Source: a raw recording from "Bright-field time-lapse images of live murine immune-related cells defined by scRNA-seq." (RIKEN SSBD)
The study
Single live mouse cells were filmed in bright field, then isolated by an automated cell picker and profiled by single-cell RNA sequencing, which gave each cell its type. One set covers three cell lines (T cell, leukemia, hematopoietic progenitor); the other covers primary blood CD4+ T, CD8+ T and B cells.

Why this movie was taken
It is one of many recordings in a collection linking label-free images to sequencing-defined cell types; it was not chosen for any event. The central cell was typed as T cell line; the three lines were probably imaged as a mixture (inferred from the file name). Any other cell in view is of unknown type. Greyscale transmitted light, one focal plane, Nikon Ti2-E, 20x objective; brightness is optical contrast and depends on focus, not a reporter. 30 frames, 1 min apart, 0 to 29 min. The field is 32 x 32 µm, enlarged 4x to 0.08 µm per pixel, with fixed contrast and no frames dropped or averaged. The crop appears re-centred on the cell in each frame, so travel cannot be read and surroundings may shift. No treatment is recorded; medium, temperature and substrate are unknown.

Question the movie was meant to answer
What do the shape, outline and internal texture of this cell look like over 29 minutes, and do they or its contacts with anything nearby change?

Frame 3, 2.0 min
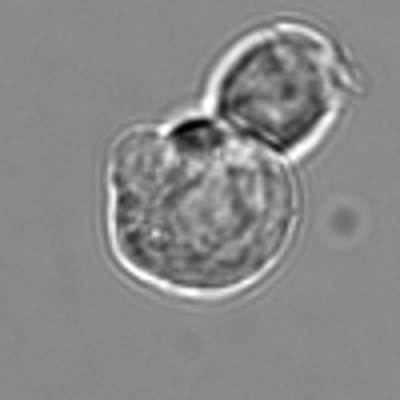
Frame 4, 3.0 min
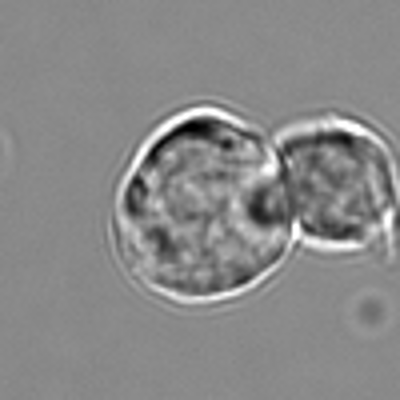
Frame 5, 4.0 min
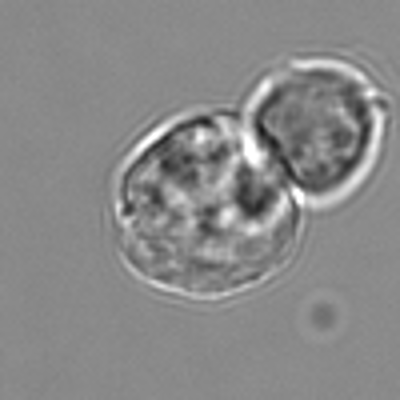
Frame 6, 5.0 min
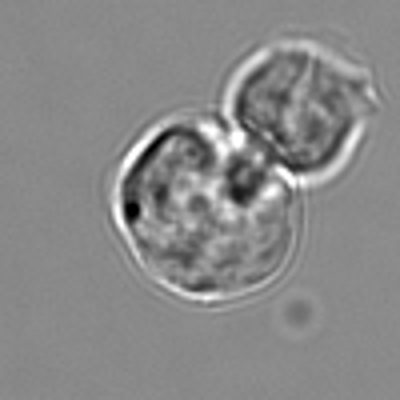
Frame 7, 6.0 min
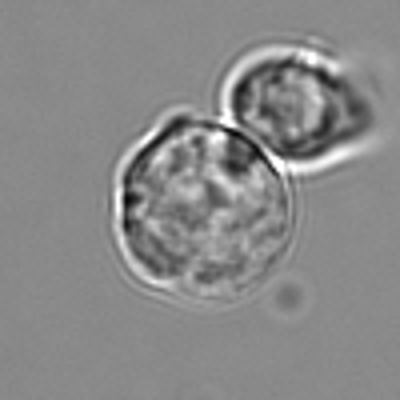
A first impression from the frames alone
The abrupt swings may be the T-line cell trailing round the neighbour, with the neighbour towing the pair. The notes describe the neighbour swinging round the T-line cell, but the crop is centred on the T-line cell, which would hide that cell's own movement. If the disc is fixed to the dish or optics, it restores a reference. My rough readings from the contact sheet give these moves for the T-line cell and the neighbour: about 7-8 against 2 µm at 2-3 min, 13-14 against 6 µm at 6-7 min, and 8-9 against 3 µm at 9-10 min. With the faint disc at 25-26 min they are about 11 against 6 µm. In all four large swings the T-line cell is the main mover. From 2 to 11 min both cells shift by roughly 23-26 µm toward the side where the neighbour usually sits. This is what a crawling neighbour dragging a round, weakly attached load would produce. It would mean the contact bears traction force and would explain why the neighbour protrudes away from it. That the disc is stationary is my inference. A drifting particle would add the same error to both cells, so it would have to jump by chance in step with each swing.

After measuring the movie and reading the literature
Crawling neighbour may tow a T-line cell
In one filmed pair, background marks show a T-line cell and the smaller cell stuck to it travelling together for over 100 µm in half an hour with the smaller cell in front, and the larger cell swinging more in most big turns; whether the smaller cell pulls it was not tested.

First, what was not shown: no measurement here tells whether one cell pulls the other. There is one pair in one movie, no force or adhesion readout, and a time-lag test found no sign that the neighbour moves first.

What is seen is the motion itself. The film is a crop that jumps after its cell, which hides travel. The first reader used a blurred disc as a landmark, and this works: the disc keeps its place on the faint fixed background texture to about 0.7 µm while the crop jumps by up to 13 µm. Cropping therefore hid the motion and did not create it; the images are not averaged or projected. A still cell in another movie jitters by 0.4 µm per step.

Against the background the pair travels 33 µm in frames 1-13 and about 80 µm in frames 14-30; the join could not be recovered. The neighbour is on the leading side in 27 of 28 steps, though any pair on a constant heading could score the same. The four swings the reader measured are right almost to the micron. Of all nine turns above 20 degrees, the T-line cell moves more in six and the neighbour in three, one of them as large as the reader's cases. The T-line cell supplies about 78% of the sideways motion, and the neighbour's path is the straighter one. So a larger cell swings about a steadier, smaller one.

The neighbour may be the engine. The pair's heading, 40 then 65 degrees, lies near the neighbour's mean tip direction, 35 then 60, and a leukemia-line cell filmed alone looks similar and crawls. Finer tests are weak: the T-line cell's tendency to step toward the neighbour is barely above a surrogate without towing (p = 0.034), and both this and the neighbour-tip test lose significance in frames where the neighbour is not clipped (p = 0.09, 13 steps; p = 0.18, 7 steps). A passive hinged load should also swing less than its leader, and here it swings more.

Two rivals stay open. One of three lone T-line cells ran for some minutes while two stayed put, so the load may crawl. A round progenitor-line cell elsewhere glides almost straight for half an hour, which suggests drift in some dishes.

I put towing at about 0.5. Cells dragging attached loads are known (PMC6364505); what is left is a live typed T-line cell as the possible load. The record does not mention it, and the paper was not found. Uncropped fields with free debris and lone cells would settle drift; force or adhesion imaging would settle who grips.

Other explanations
(1) The T-line cell also crawls, pushing from behind or walking round the neighbour (about 0.25). For: 78% of swing variance is its own sideways motion; one of three lone T-line cells ran at 6-15 µm/min for minutes; no lag in the neighbour's favour. Against: it is round with no persistent front; 2 of 3 lone T-line cells stay put. It can coexist with towing.
(2) Shared fluid or dish drift (about 0.2). For: a round progenitor-line cell in another movie runs 26 valid steps at median 10.9 µm/min, straightness 0.98, which looks like drift; other travelling cells also head toward +x; the pair's heading is not tied to the cell-cell line. Against: pair speed is stop-and-go and mean heading lies near the neighbour's tip direction. Drift alone cannot make the two cells move differently, so it does not explain the swings.
(3) Stage jitter or a wandering disc (about 0.03). Against: disc and background agree; a still cell elsewhere jitters 0.4 µm median, 1.0 µm maximum; a shared shift cannot make the two cells differ.
(4) Segmentation and clipping (about 0.02 for the large swings). Circle-fit and centroid tracks of the T-line cell agree; clipping does weaken the fine direction tests.

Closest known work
PMC6364505 (opened, passages): Dictyostelium cells pick up particles by unspecific adhesion and drag them, including particles several times their size. Same: a crawling amoeboid cell hauling a round attached load. Differs: species, inert load; towing is established there and only inferred here. Left as new: a live typed T-line cell as the possible load, and the per-minute swing measurements. A report of motile B-T cell conjugates with one cell leading is recalled from memory only; the id tried was not in the open collection and search did not find it, so it is a lead, not a test. PMC11520405 (not opened, opening seen) notes immune cell velocities above 10 µm/min, compatible with speeds here. Uropod papers returned in checks were not opened.

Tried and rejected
Disc drifting alone: rejected. Joining frames 13 and 14: ambiguous, tracks kept apart. 'T-line cell is the main mover in every large swing': rejected, 6 of 9. Pair direction following the cell-cell line: not found. Neighbour leading in time: not found. Strong reading of the T-line alignment (p < 0.001): withdrawn, because a surrogate without any towing rule gives nearly the same value. In a check the tip angle of frame 30 was flipped by hand by 180 degrees; a check repeats the test with the measured angle (p = 0.003) and without that step (p = 0.009). Net paths of other4, other5 and other7 in a check discarded for false jumps; only individually valid steps used for other5 and other7. Gain view was saturated and unused. The last search was refused.

